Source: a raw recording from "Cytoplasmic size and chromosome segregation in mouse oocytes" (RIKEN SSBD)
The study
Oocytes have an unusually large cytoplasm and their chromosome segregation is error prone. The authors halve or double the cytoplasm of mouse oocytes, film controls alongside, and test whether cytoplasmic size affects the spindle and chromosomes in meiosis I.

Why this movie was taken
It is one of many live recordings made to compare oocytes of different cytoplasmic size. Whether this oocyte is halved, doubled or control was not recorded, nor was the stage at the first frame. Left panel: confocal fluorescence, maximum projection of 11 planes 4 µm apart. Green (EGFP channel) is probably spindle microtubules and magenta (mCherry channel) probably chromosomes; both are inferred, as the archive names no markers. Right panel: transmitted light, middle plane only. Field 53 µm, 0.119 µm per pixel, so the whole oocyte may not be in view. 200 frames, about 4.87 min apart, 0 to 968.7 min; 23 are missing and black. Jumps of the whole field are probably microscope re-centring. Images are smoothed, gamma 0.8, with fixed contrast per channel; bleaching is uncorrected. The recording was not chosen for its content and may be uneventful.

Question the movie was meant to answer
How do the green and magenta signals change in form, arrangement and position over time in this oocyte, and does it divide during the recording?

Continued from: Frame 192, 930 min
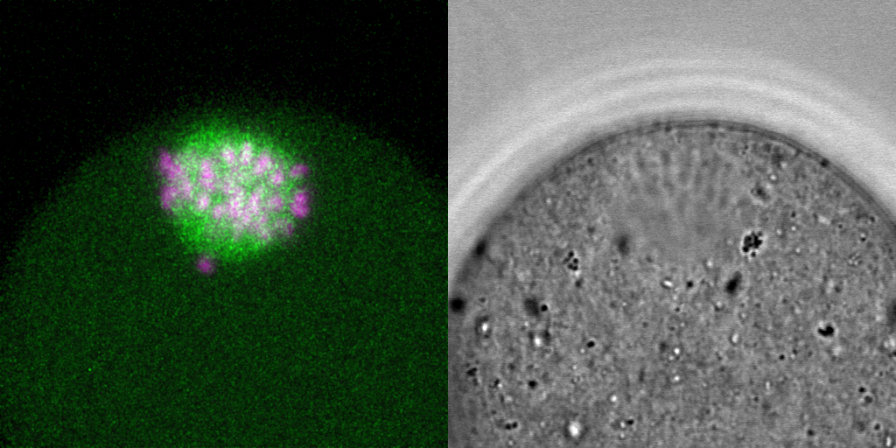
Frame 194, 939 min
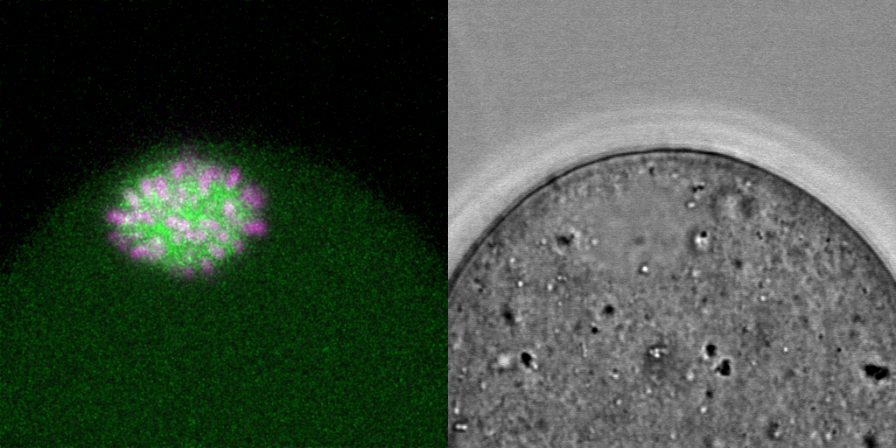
The oocyte still holds its rebuilt spindle in a probable metaphase II-like state, and the spindle turns until one pole points nearly along the line of view. Microtubules extend beyond the chromosomes at both ends at 930 min and less so at 935 min. By 939 min chromosomes edge almost the whole array, now about 19 by 15 µm, with more scattered across it, as expected of a broad plate seen face-on. About 30 separate bodies can be made out, against at most 20 in a face-on plate of another oocyte in this set that shed a polar body. Splayed sisters could add to the number, but this favours retention of both anaphase sets. The elongated bodies seen in transmitted light to 935 min are gone from the granule-poor spindle zone at 939 min, so the plate probably left that focal plane. Granules rearrange completely, again favouring cell rolling.

The stranded body stays beyond its pole at 935 min but is not distinct at 939 min. Projection over the plate explains this better than sudden congression. No furrow forms. Two anaphase sets overlapping in depth would be hard to exclude from this view alone, but nothing positively indicates that the arrest has ended.

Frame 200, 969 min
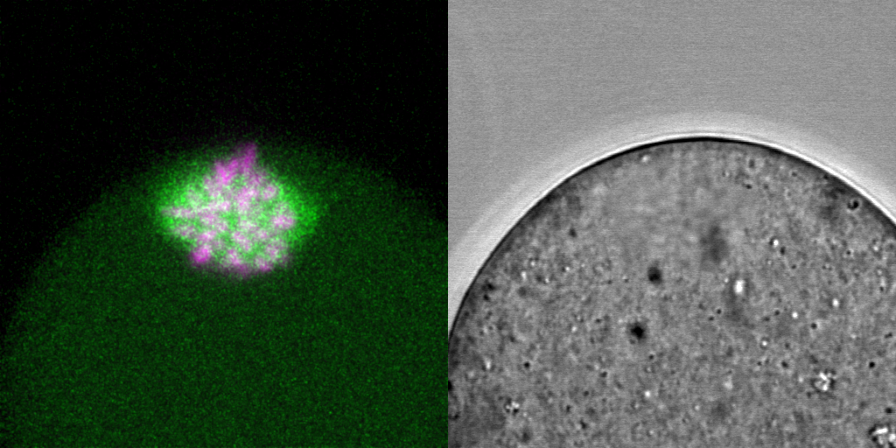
The oocyte ends the recording as one undivided cell, still in a probable metaphase II-like state. Its spindle turns partly back from the end-on view. Chromosomes edge most of the array until 954 min, but at 959–964 min microtubules again extend beyond them at both ends of a spindle about 20 µm long. The chromosomes remain one broad group across its middle, arguing against the two overlapping anaphase sets that could not be excluded at 939 min. Granules rearrange again, so cell rolling still explains the turn best.

A faint body lies just outside the microtubules at 959 min, and one sits at the chromosome group's edge at 964 min. Either could be the stranded chromosome, but neither can be traced to it, and none is distinct at 969 min, so its congression is unresolved.

By 964–969 min one edge of the plate projects close to the cortex, without a bulge or furrow. Homologue segregation therefore occurred, but cytokinesis failed and no polar body remained; probable cytostatic arrest has held since.

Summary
This mouse oocyte entered meiosis I, separated its homologues, then failed to divide. At 0 min its chromatin surrounded a nucleolus, probably in prophase arrest. Between 15 and 24 min the nucleolus vanished, probably because Cdk1 had triggered nuclear breakdown and chromosome condensation. From 39 min microtubules grew among the chromosomes without centrioles, holding the bivalents mostly around a rounded mass through 282 min. Motors probably sorted this into a bipolar spindle by 302–321 min, and most bivalents aligned by 419–433 min.

Two chromosome sets were apart by 472 min, as expected once separase cuts arm cohesin, and the cortex already furrowed between them. Each set entered its own cortical bulge. The furrow narrowed the midzone to a thread by 555 min, but the thread was gone by 565 min and both bulges had retracted by 574 min, returning both sets to one cytoplasm. Each set had its own microtubule mass; these merged by 584–589 min and became one bipolar spindle by 672 min. The oocyte then stayed in a probable metaphase II-like arrest to 969 min, while its spindle repeatedly turned, probably with cell rolling.

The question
The movie answers this largely, but not completely. The chromosome signal changes from a perinucleolar shell (0 min) to a ring around microtubules (102–282 min), a band (419–433 min), two separated sets (472–574 min) and one rebuilt plate (from 672 min). The microtubule signal goes from diffuse to a ball, a bipolar spindle, a bent midzone, two masses and one shared spindle. The spindle starts off-centre and lies against the cortex by 467 min. The oocyte attempts division at 472–560 min but is undivided from 574 min. Its migration path, blurred by rolling and re-centring, and exact chromosome number remain unclear. The visible outline fits a circle about 60 µm across, small for a mouse oocyte (70–80 µm, PMC4728387), so it may be a halved one; but its treatment is unrecorded, and one movie cannot show an effect of cytoplasmic size.

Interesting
1. Each anaphase set occupied its own bulge, and both bulges regressed (477–574 min). A spindle lying parallel to the cortex may have induced two protrusions; in anaphase II one normally collapses as the spindle rotates, before the furrow closes at the base of the other (PMC8448345). Another oocyte in this set, with its spindle pointing outward, made a single polar body. The event is clear; the cause is a guess. Imaging actin, myosin II and RhoA in three dimensions, while altering spindle orientation, would test it.

2. Two separate microtubule masses became one bipolar spindle (574–672 min). Motors probably pooled both sets, which could make a diploid egg. Total chromosome signal did not fall, whereas it halved in an oocyte that shed a polar body, and about 30 bodies are separable at 939 min, more than the usual 20. Retention of both sets is therefore probable, though not of every chromosome. Kinetochore counts in chromosome spreads would test ploidy, and inhibiting kinesin-5 or dynein after regression would test the mechanism.

3. A small chromosome body recurs near one spindle pole (755–935 min), and from 779 min it is visible in most frames, riding with that pole as the spindle turns. It may be attached to one pole or weakly captured, risking aneuploidy. One persistent body is probable; its attachment is unknown. Finer z-sampling with kinetochore labels, cold-stable microtubule staining and Mad2 imaging would help.

